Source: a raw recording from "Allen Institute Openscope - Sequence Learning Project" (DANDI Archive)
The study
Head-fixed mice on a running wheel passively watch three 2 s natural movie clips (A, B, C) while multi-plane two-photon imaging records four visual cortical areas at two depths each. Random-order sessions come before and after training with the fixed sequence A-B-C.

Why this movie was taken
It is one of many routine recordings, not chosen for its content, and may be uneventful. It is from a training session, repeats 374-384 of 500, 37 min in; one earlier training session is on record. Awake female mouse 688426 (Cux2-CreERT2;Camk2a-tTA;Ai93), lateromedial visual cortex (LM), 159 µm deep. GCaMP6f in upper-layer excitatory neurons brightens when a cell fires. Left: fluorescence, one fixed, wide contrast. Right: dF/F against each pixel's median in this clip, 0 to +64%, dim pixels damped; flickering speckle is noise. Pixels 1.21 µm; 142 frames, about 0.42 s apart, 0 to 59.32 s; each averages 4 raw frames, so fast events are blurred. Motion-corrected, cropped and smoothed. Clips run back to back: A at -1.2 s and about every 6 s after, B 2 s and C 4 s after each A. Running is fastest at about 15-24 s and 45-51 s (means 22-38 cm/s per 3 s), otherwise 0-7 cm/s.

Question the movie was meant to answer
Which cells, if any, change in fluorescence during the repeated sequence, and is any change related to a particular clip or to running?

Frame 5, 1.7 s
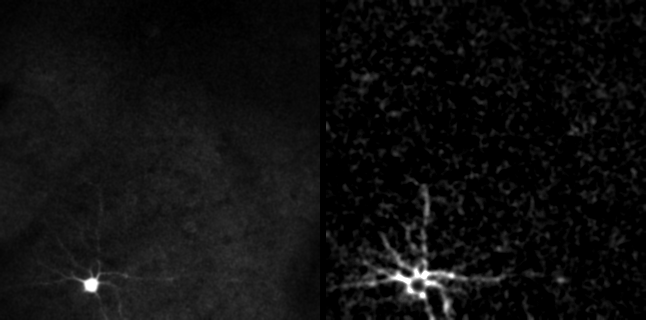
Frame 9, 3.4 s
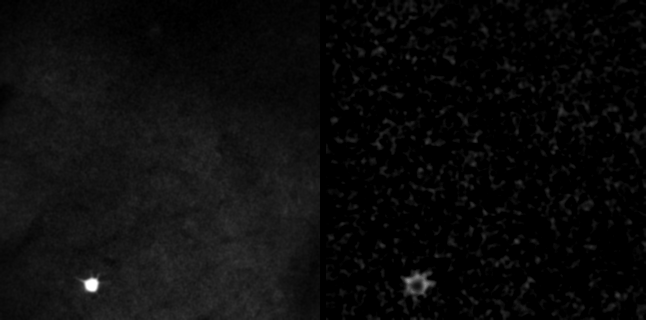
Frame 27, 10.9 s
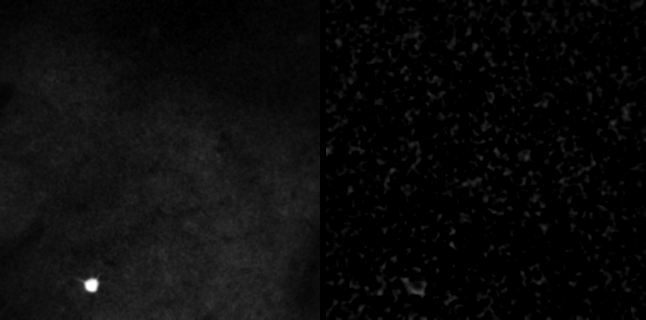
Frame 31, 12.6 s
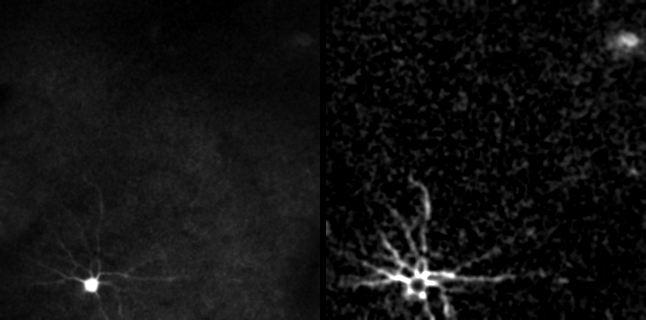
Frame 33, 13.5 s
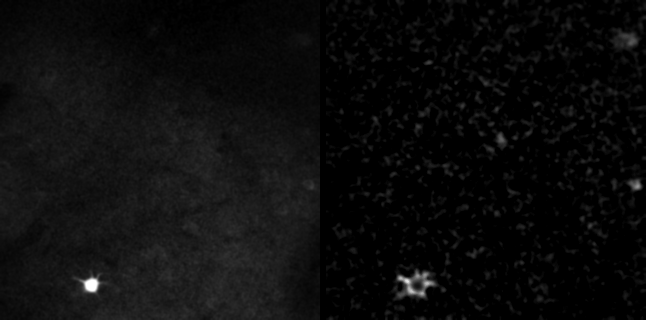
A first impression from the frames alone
Burst intervals of the bright neuron shorten step by step, then reset after a pause of about 12 s. Seen, using the onsets in the notes: the intervals are about 8.5, 3.1, 12.2, 4.0, 2.1, 12.2, 6.5, 4.5, 2.9 and 2.1 s. The neuron accelerates after each of two pauses of nearly equal length, and the movie ends in the fastest part of the last train. Only two of the nine steps between intervals lengthen. By my count a random ordering of ten intervals would do this about 1% of the time, or about 4% if the weak 28.6 s burst is dropped. I found the pattern after seeing the data, so it is only a lead. Inference: a slow process in the cell (such as build-up of excitability and reset by calcium-activated potassium current or pump current) or a slow network or arousal cycle could organise the bursts better than the clips do. The 12 s pauses are also about two sequence cycles, so the stimulus is not excluded.

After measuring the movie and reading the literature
Neuron's accelerating burst rhythm may be chance
Eleven large bursts of one very bright mouse visual-cortex neuron came in an order that looked like repeated speeding up after a pause, but the order weakens when small events are counted, did not recur in a later recording of the same cell, and is most likely chance.

The tests that would decide this, the whole session at native frame rate and the predicted pause after the clip, cannot be run here, and the repeat in the same cell came out against it.

The bright neuron fires real, large calcium bursts that light up its dendrites. Measured on dendritic pixels, there are eleven, at the times listed by the first reader. Their peak intervals are 7.6, 3.4, 12.2, 3.8, 2.1, 12.6, 6.3, 4.6, 2.5 and 2.1 s. Seven of nine steps shorten (shuffle p about 0.02), and frame averaging did not create this, because +-0.21 s of timing error leaves it intact.

The rhythm depends on what counts as a burst. The soma edge also rises at 8.0, 34.9 and 40.0 s, locally and without a matching change nearby; two of these are inside the second '12 s pause', though the first pause has no clear event. Counting soma-edge events gives p 0.18-0.71 at five thresholds; dendrites pass at one of five. Any one extra event moves p to 0.059, and allowing for cutoff choice it is about 0.10. A final run of five falling intervals arises in 4-7% of random orders.

The same cell, matched by the surrounding field (correlation 0.86), was filmed two days later in the same sequence. There, 4 of 7 dendritic steps lengthen; a simulated ramp does that in 3% of runs. Its soma at the loosest threshold gives 3 of 10, p=0.059, so this is not one-sided. The random-order movie has too few bursts to count. The test is weak: power is 0.45 for ten intervals and 0.21 for eight.

Ordinary influences may shape timing. Seven of eleven bursts, the largest, peak 1.3-2.9 s after clip A starts, but all eleven show no locking (p=0.31), nor does the later session (p=0.94). Drive is lower during running in three of three movies of this mouse, significantly in none.

A potassium-current or pump cause is untested. Larger bursts tend to precede longer intervals (rho 0.59, p=0.07, n=10), which needs no stepwise ramp. The nearest paper opened is theory of spike-interval correlations; no source paper was found.

A 59 s excerpt with two full pause-to-train cycles from one cell can readily show a striking order. Irregular bursting ordered by chance is my best explanation, about 75%.

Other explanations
1. Clip timing contributing (about 25%). For: the 7 of 11 largest bursts peak 1.3-2.9 s after A onset (R=0.86, p about 0.006, cutoff chosen afterwards); per-cycle rotation test p=0.033. Against: all 11 bursts p=0.31, 9 bursts p=0.10; rec_16015418, same sequence, vector strength 0.08, p=0.94. If true, 12.2 s pauses are two sequence cycles.

2. Running contributing (about 20%). For: drive running/still is 0.44, 0.03, 0.55, lower in 3 of 3 movies of this mouse; first pause overlaps running. Against: circular-shift ranks 2, 3 and 6 of 19, 0 of 3 significant; second pause is nearly all at rest; the 49.2 s onset is in a 22 cm/s bin (a check and movie record).

3. Intrinsic slow ramp and reset (about 7%). For: burst size against next interval rho 0.59, p=0.07, n=10. Against: previous interval does not predict burst size (rho 0.19, p=0.60); interval correlation r1 is weak and negative in the soma traces (-0.05 to -0.49); no repeat. A long pause after a large burst would not need a stepwise ramp.

4. Over-expressing or unhealthy cell: fits the bright soma (inference, untested); does not predict interval order.

5. Processing. Motion: at most 0.2 px. Four-frame averaging: +-0.21 s jitter leaves the order, so it did not create it, but can hide weak or close bursts. Saturation hides soma amplitude. Excerpting 59 s leaves only two full pause-to-train cycles and could readily have produced a striking order.

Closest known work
Nearest opened: PMC8428727 (passages), theory of interspike-interval correlations from adaptation and slow noise. Same: order between successive intervals explained by slow currents. Differs: model spikes, adaptation typically 50 ms-1 s, not bursts seconds apart in mouse LM. What would be left as new is a stepwise shortening with reset in one cortical cell in vivo, which these data do not establish.
PMC5604087 (passages): epileptiform events in GCaMP6 lines, 1 of 7 Cux2;Camk2a;Ai93 mice. Same transgenes; population events, not one cell's intervals.
PMC10849505 (passages): sequence learning in mouse V1 L2/3; similar paradigm, no burst-interval result in the passages read.
Not opened, listings only: PMC7468258 (slow afterhyperpolarisation in L5 cells); PMC10444573 (Na/K pump bursting).
No match for shortening-with-reset in cortex in vivo; title/abstract searches only.

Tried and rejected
- Other cells as controls (six movies): 7 cells with at least 7 events, 18 of 42 steps lengthen, 0 reach p<0.025. Most had too few events to reach it, and the detector missed the bright cell's centre in the main movie, so little weight.
- First dendrite mask in rec_16015434 was contaminated by another cell, replaced by the shifted main-movie shape.
- Random-order movie as a failed repeat: withdrawn, since 5 dendritic peaks have no power.
- 55.5 s as an extra event: withdrawn, 2.6-unit rise.
- Clip locking of large bursts: failed in rec_16015418. Running suppression: not significant in any of 3 movies.

